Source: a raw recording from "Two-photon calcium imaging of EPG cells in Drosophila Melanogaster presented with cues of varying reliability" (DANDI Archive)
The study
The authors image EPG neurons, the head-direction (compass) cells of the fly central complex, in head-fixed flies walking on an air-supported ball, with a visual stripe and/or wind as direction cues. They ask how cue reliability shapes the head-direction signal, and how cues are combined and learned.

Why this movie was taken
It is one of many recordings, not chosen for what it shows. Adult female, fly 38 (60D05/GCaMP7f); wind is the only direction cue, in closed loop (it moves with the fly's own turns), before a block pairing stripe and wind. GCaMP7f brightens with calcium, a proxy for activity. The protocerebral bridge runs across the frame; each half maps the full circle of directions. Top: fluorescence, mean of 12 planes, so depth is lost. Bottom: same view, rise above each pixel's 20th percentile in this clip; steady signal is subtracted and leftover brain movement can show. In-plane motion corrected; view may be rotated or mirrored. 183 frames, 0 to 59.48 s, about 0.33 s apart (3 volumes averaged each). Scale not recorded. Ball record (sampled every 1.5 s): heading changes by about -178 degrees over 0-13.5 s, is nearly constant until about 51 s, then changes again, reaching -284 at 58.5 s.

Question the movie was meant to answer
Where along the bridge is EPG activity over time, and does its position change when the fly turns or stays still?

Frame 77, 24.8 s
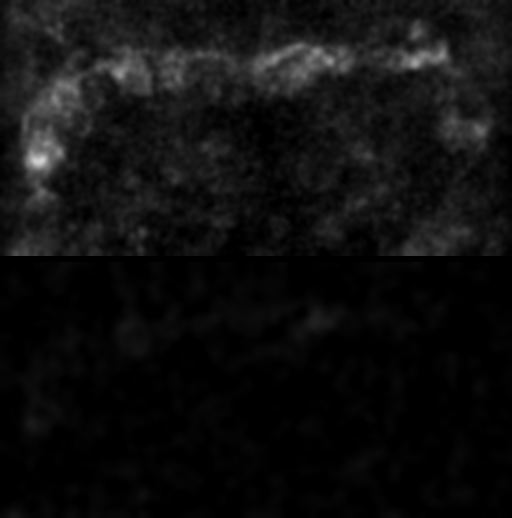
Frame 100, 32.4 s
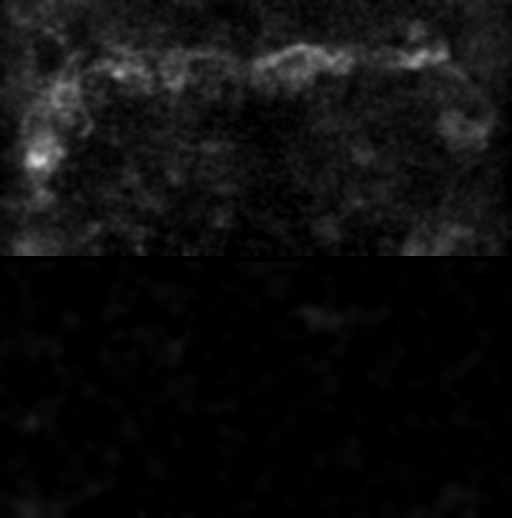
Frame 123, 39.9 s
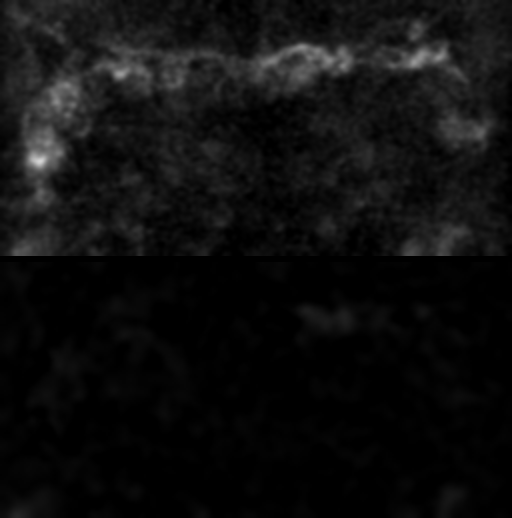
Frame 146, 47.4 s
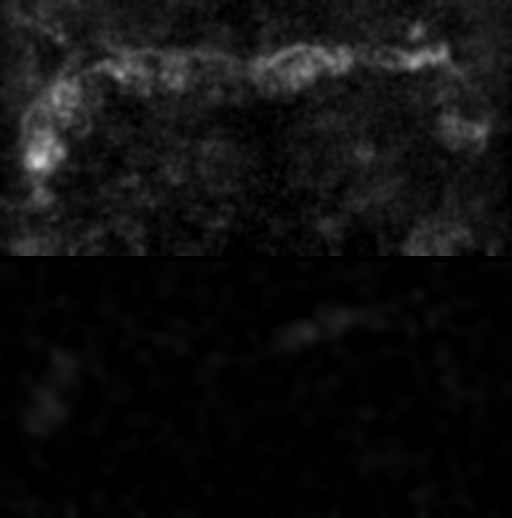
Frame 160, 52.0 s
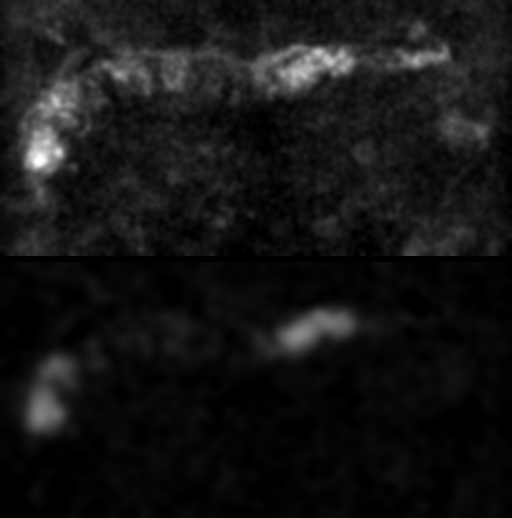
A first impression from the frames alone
After about 30 s near baseline, the EPG bump re-ignites in one place before heading changes. Seen: matching sites in both halves rise together at 51.6-52.0 s from near baseline, while the ball has turned only about 4 degrees by 52.5 s. The sites are close to where activity was centred at about 14 s and where faint flickers occurred. Inference: either a very weak bump kept its place through the pause, or a nearly silent ring was re-seeded at the same place by an almost unchanged wind direction. Calcium imaging cannot tell these apart here. The return comes with the brain's shift to its walking position, but the selective rise of two matched sites is hard to get from depth change.

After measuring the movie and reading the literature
Fly compass fades at rest, then re-lights locally
When this fly stood still its compass signal nearly vanished and then lit up again at matching places in both halves of the brain structure that carries it; a faint paired flicker remained during the rest, but whether this stores the old direction or just marks favoured places is untested, and fading and return were already reported.

EPG neurons form the fly's compass: one bump of activity, seen once in each half of the protocerebral bridge. In this wind-only recording the fly stops turning at about 13 s and turns again after about 51 s.

The tests that would settle storage are missing: many pauses at different headings, a calcium-independent marker and electrophysiology. The one available test, normalising by each site's dynamic range, went against it: match of the resting pattern to the restart falls from 0.87 to 0.31.

The return itself is real and local. Matched sites in both halves rise from 51.64 s and reach +54 to +98% by 51.96 s, while a bright site changes by 5%. Depth change would hardly choose two matched sites. Ball samples every 1.5 s mean 'before heading changes' holds only for a large net turn.

That it returned where it had been is less clear. Activity at 14 s is spread over the bridge, and the last residue at 17-18 s lies elsewhere. The last compact bump, at 11.1-11.8 s, matches the restart (r 0.77-0.92) but falls in a brain movement. The heading-to-bump offset differs by about 150 degrees before the stop and after restart, so the earlier wind map did not set the place.

The pause is not silent. From 25 to 51 s the outer sites of half A and partners in half B vary together (r 0.90; 0.83 after motion and posture regression), with roughly the walking pairing in three windows, though not at 19-25 s. Amplitude is about 4% against 88% at restart. The pattern is robust in 2 of 3 near-silent pauses (main, fly 30) and marginal in fly 38's stripe recording. Averaging over planes could let axial movement add shared flicker.

Whether it stores direction is undecided. The resting mode resembles most walking frames about as well as the restart (39th percentile) and lies near the same glomeruli in fly 38's two recordings. In fly 30 activity slides back to a favoured site with heading steady. Of 3 other movies, 1 (fly 43) returns in place (r 0.96), and its bump never vanished.

The main event is known. PMC5306390, citing Seelig and Jayaraman 2015, says the bump fades in long-stationary flies and typically reappears in place, and proposes subthreshold storage. The source paper says the bump is stable at rest and excludes immobile periods. What is left is a modest lead: weak paired activity during the fade.

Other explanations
1. Favoured sites or unequal gain. FOR: fly 38's two pauses give the mode near the same glomeruli; correlation with dynamic range 0.68-0.88 in 4 of 4 recordings; in fly 30 the signal slides from A~100/B~215 to A~54/B~186, its first restart site, with ball heading at 28 degrees. AGAINST: fly 43 restarts at its own pre-stop place; dynamic range in one clip partly reflects which directions the bump visited, so the range test is not decisive. About 45%; can coexist with residual activity. 
2. Re-seeding by the wind. AGAINST an unchanged wind map: heading-to-bump offset is -33 deg (R 0.97) before the stop and 178 deg (R 0.99) after restart; bout-1 map predicts 126-148 deg at -181, observed 7-14 deg. FOR: the bump had already moved by 11.1-11.8 s, so a wind anchor with a new offset remains possible. Phases are approximate (glomerular spacing inferred). About 15%. 
3. Depth or posture shift. Off-bridge pattern changes at 52 s and the posture proxy correlates 0.45-0.48 with both halves in the pause; time-shift nulls do not remove synchronous motion. But two paired sites rise while bright B215 stays flat, and r 0.83 survives regression. About 5% as main cause of the restart, 10% of the flicker. 
4. Shared light-source or background noise: background r -0.04, -0.07. Under 3%.

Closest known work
Nearest: PMC5306390 (opened by keyword). Citing Seelig and Jayaraman 2015, it says that when the fly was stationary for a long time the bump would sometimes fade but typically reappeared in the same location on moving, and proposes subthreshold storage; its model also has preferred discrete positions. Same: fade and return, storage idea, favoured-site idea. Left as possibly new: measured weak paired activity during the fade, and the offset change across this stop. 
PMC9477501 (opened): representation persists when standing still in darkness, citing Seelig 2015 and Turner-Evans 2020. 
PMC4704792 (id from memory, meant as Seelig and Jayaraman): tried, not in the open collection; unread. 
PMC5440168 (opened): EPG bump amplitude rises with angular velocity; passages read do not show fading to silence. 
PMC8297946 (opened): model in which rising R5 activity makes the bump vanish; says decreasing amplitude not seen experimentally. 
PMC10881393 (opened): excludes standing epochs.

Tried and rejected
Population-vector phase of single pause frames (too little signal). Duplicate or spliced frames: none (minimum frame difference 4.66). Saturation: none in sampled pause frames; walking frames clip, so restart amplitudes and dynamic range at the brightest pixels are lower bounds. Range-normalised site ranking: unstable at A6. Projection and averaging: mean of 12 planes and 3 volumes can mix depths and turn axial movement into brightness, and hides single-plane detail; it cannot easily create pairing between distant halves, but could inflate shared flicker. Excerpting: the clip is the stretch with most turning of three, and only one pause was chosen here, so rates of return in place cannot be estimated; fly 30's clip cuts off the approach to its first pause. The lower panel's 20th-percentile subtraction was not used for measurements here. Searches in PMC for fading and recovery found only secondary statements.

